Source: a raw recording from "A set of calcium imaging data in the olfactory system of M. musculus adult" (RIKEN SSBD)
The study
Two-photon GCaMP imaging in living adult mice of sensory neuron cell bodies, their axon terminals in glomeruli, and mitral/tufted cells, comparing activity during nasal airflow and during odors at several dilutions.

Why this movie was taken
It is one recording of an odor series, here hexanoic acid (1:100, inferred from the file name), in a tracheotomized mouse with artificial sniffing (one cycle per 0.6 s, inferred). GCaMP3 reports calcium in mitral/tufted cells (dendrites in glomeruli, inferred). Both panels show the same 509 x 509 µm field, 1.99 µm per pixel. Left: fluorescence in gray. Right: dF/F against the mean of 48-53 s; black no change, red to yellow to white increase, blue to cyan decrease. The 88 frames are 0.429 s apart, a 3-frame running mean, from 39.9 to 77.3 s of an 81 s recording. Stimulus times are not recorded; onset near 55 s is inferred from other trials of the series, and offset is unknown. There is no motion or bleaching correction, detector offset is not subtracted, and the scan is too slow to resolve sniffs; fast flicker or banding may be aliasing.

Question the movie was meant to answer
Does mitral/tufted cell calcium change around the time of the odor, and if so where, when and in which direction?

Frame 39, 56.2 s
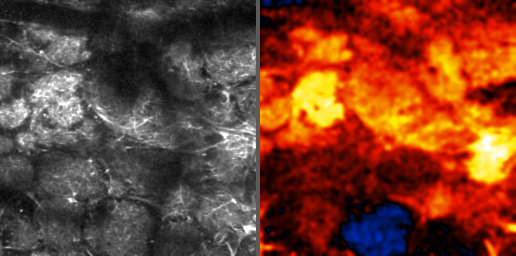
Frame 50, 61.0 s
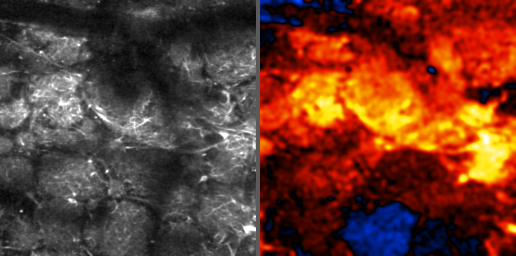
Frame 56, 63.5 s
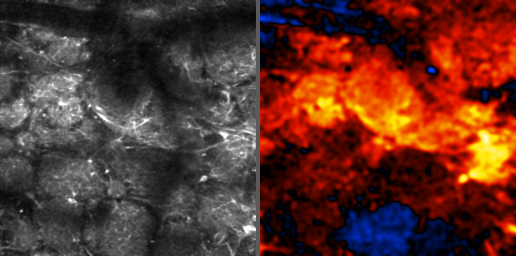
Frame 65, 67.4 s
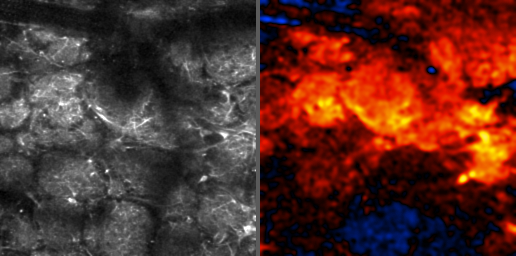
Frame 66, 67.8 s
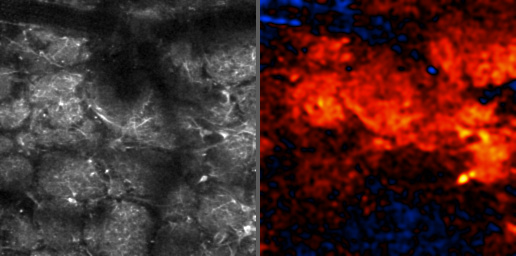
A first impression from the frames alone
One glomerulus responds twice: with the odor, then again as its neighbours shut down. Its tufts reach about 50% above reference at 56.2 s, sag through the plateau, then climb to about 60% near 70 s after the shared excitation has collapsed, and are still raised at 77.3 s. A rise after the collapse cannot be slow indicator decay. During the odor the signal spills across its borders, but late it is confined to one sharp polygon, so the second response belongs to a single glomerulus. Because this glomerulus also fluctuates with sampled sniffs at rest, airflow-driven input released from inhibition is a leading explanation; an odor-off sensory input is another.

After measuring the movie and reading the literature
One smell-map unit revives when the odor ends
In all three recordings of one mouse brain field, one cluster of nerve-cell dendrites lit up with the odor, faded partway, and brightened again around the time nearby clusters went dark, pulsing once more with the sniff timing it had before the odor.

The cause of this effect cannot be tested here: there is no blank, dilution, axon-terminal or pharmacological control, and odor offset is not recorded. What can be tested is whether the effect is there, and it is.

Near the upper right edge lies a polygonal glomerulus whose mitral/tufted tufts brighten twice. In the main trial they peak at 56.7 s (about +60%), sag to about +30%, and return to about +50% at 70.4 s. The second rise starts at about 68 s, as strongly driven neighbours reach half their fall, so it accompanies the collapse. The rise is absolute and sharp-edged, and the dendritic texture brightens too; drift is 0.2 pixel or less. Averaging and excerpting could not produce it, though out-of-focus light inflates the first peak.

It re-brightens in 3 of 3 trials, but late means barely differ from the raw plateau in the other two, and in trial 4 the climb is slow, peaking at 75 s. Among 18 regions it is the only one to do so in two trials; in trial 4 two others join it. Two small cells also brighten again in every trial.

A 0.6 s sniff sampled this way aliases to 0.66 Hz. The glomerulus shows that rhythm at rest, and at two to two-and-a-half times the resting amplitude after the odor, when strongly driven neighbours have lost it. Relative to another sniff-locked glomerulus its phase is 167-172 degrees at rest, 105-115 during odor and 154-166 afterwards, robust to analysis settings. The late response thus keeps resting sniff timing, which argues against activity independent of the nose.

Several results limit this. The raw rhythm is already large in the plateau, and plateau phase becomes unstable when neighbour light is subtracted. Another glomerulus sharing the resting phase does not rebound, and the odor-suppressed one recovers without overshoot. Resting airflow alone is therefore insufficient. Release from inhibition is one inference; recovery of sensitive sensory neurons as leftover odor clears is nearly as likely.

The nearest paper read, PMC13066794, already reports OFF responses lasting seconds in mitral/tufted glomerular dendrites and suggests release from inhibition. OFF responses are also known in juxtaglomerular cells (PMC3578271) and occasionally mitral cells (PMC4219419). What remains is narrow: in one glomerulus, 3 of 3 trials, odor excitation is followed by a second excitation at the resting sniff phase. The source paper could not be opened.

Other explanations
1. Lingering odorant on a very sensitive receptor whose neurons were desensitised or over-driven at 1:100 and recover as concentration falls. About 37%. For: slow and variable late response; in trial 4 two other regions re-rise and the dark centre stays raised for 10 s. Against, weakly: resting rather than odor-period phase, though a weak odor may have its own phase. Not testable without dilutions.
2. Valve, pressure or flow change at offset. About 8%. For: abrupt in trial 5. Against: maxima vary from 70.4 to 75.2 s and mostly one glomerulus rises. No blank to test it.
3. Persistent network or cortical feedback activity without sensory drive. About 8%. Against: late signal is sniff-modulated (3.1-3.3% of F, 2.0-2.3% at rest).
4. Artefact. About 5%. Excerpting to 39.9-77.3 s hides whether it ever returns to baseline. The 3-frame mean blurs timing by about 0.4 s and shrinks the rhythm about fivefold but cannot create a rise lasting seconds. Referencing to 48-53 s sets amplitude, not direction. Single-plane scanning lets out-of-focus light in, which inflates the first peak and shapes the sag. Drift is 0.2 px or less.

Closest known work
NEAREST: PMC13066794 (passages read): two-photon imaging of mouse mitral/tufted dendrites in glomeruli; distinct populations respond at odor onset and offset, OFF responses persist for seconds, release from odor-evoked inhibition suggested. Same: cell type, compartment, glomerular OFF response. What is left as new: one glomerulus doing both, 3 of 3 trials, with the late response at its resting sniff phase; sniff phase was not seen in the passages read. Differs also in 5 s odors and GCaMP6f.
PMC3578271 (passages read): OFF responses in juxtaglomerular neurons, tied to offset by varying duration. Relevant to the two re-brightening cells; differs in cell type and odor.
PMC4219419 (passages read): mitral cells occasionally show off-responses; none in almost 1,000 external tufted cell-odor pairs.
PMC8059884 (passages read): suppressive calcium responses nearly always accompany reduced glutamate input; some responses facilitate (hexanoic acid example) or decay slowly after offset. Weighs against lateral inhibition of the tufts themselves.
PMC13116878 (passages read): basal glomerular activity depends partly on airflow; cites airflow responses in about 50% of glomeruli for axons and 80% for mitral dendrites. No OFF response in the passages read.
PMC4585128 (passages read): odor responses are reduced after a 30 s odor; opposite sign, different test.

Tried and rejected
- Slow indicator decay: rejected, the signal rises in absolute terms in 3 of 3 trials.
- Motion or focus: drift 0.2 px or less; texture rises with the mean.
- Pure spill-over: rejected late; partly true early.
- 'Only this glomerulus': holds in 2 of 3 trials, fails in trial 4.
- Every resting sniff-locked glomerulus rebounds: not supported.
- Cleaning the plateau phase by subtracting neighbour light: inconclusive, depends on the factor.
- One source for the glomerulus and the two cells: late correlations 0.68 to 0.83 in trials 5 and 6, -0.50 and -0.75 in trial 4.
- Source paper: not found.

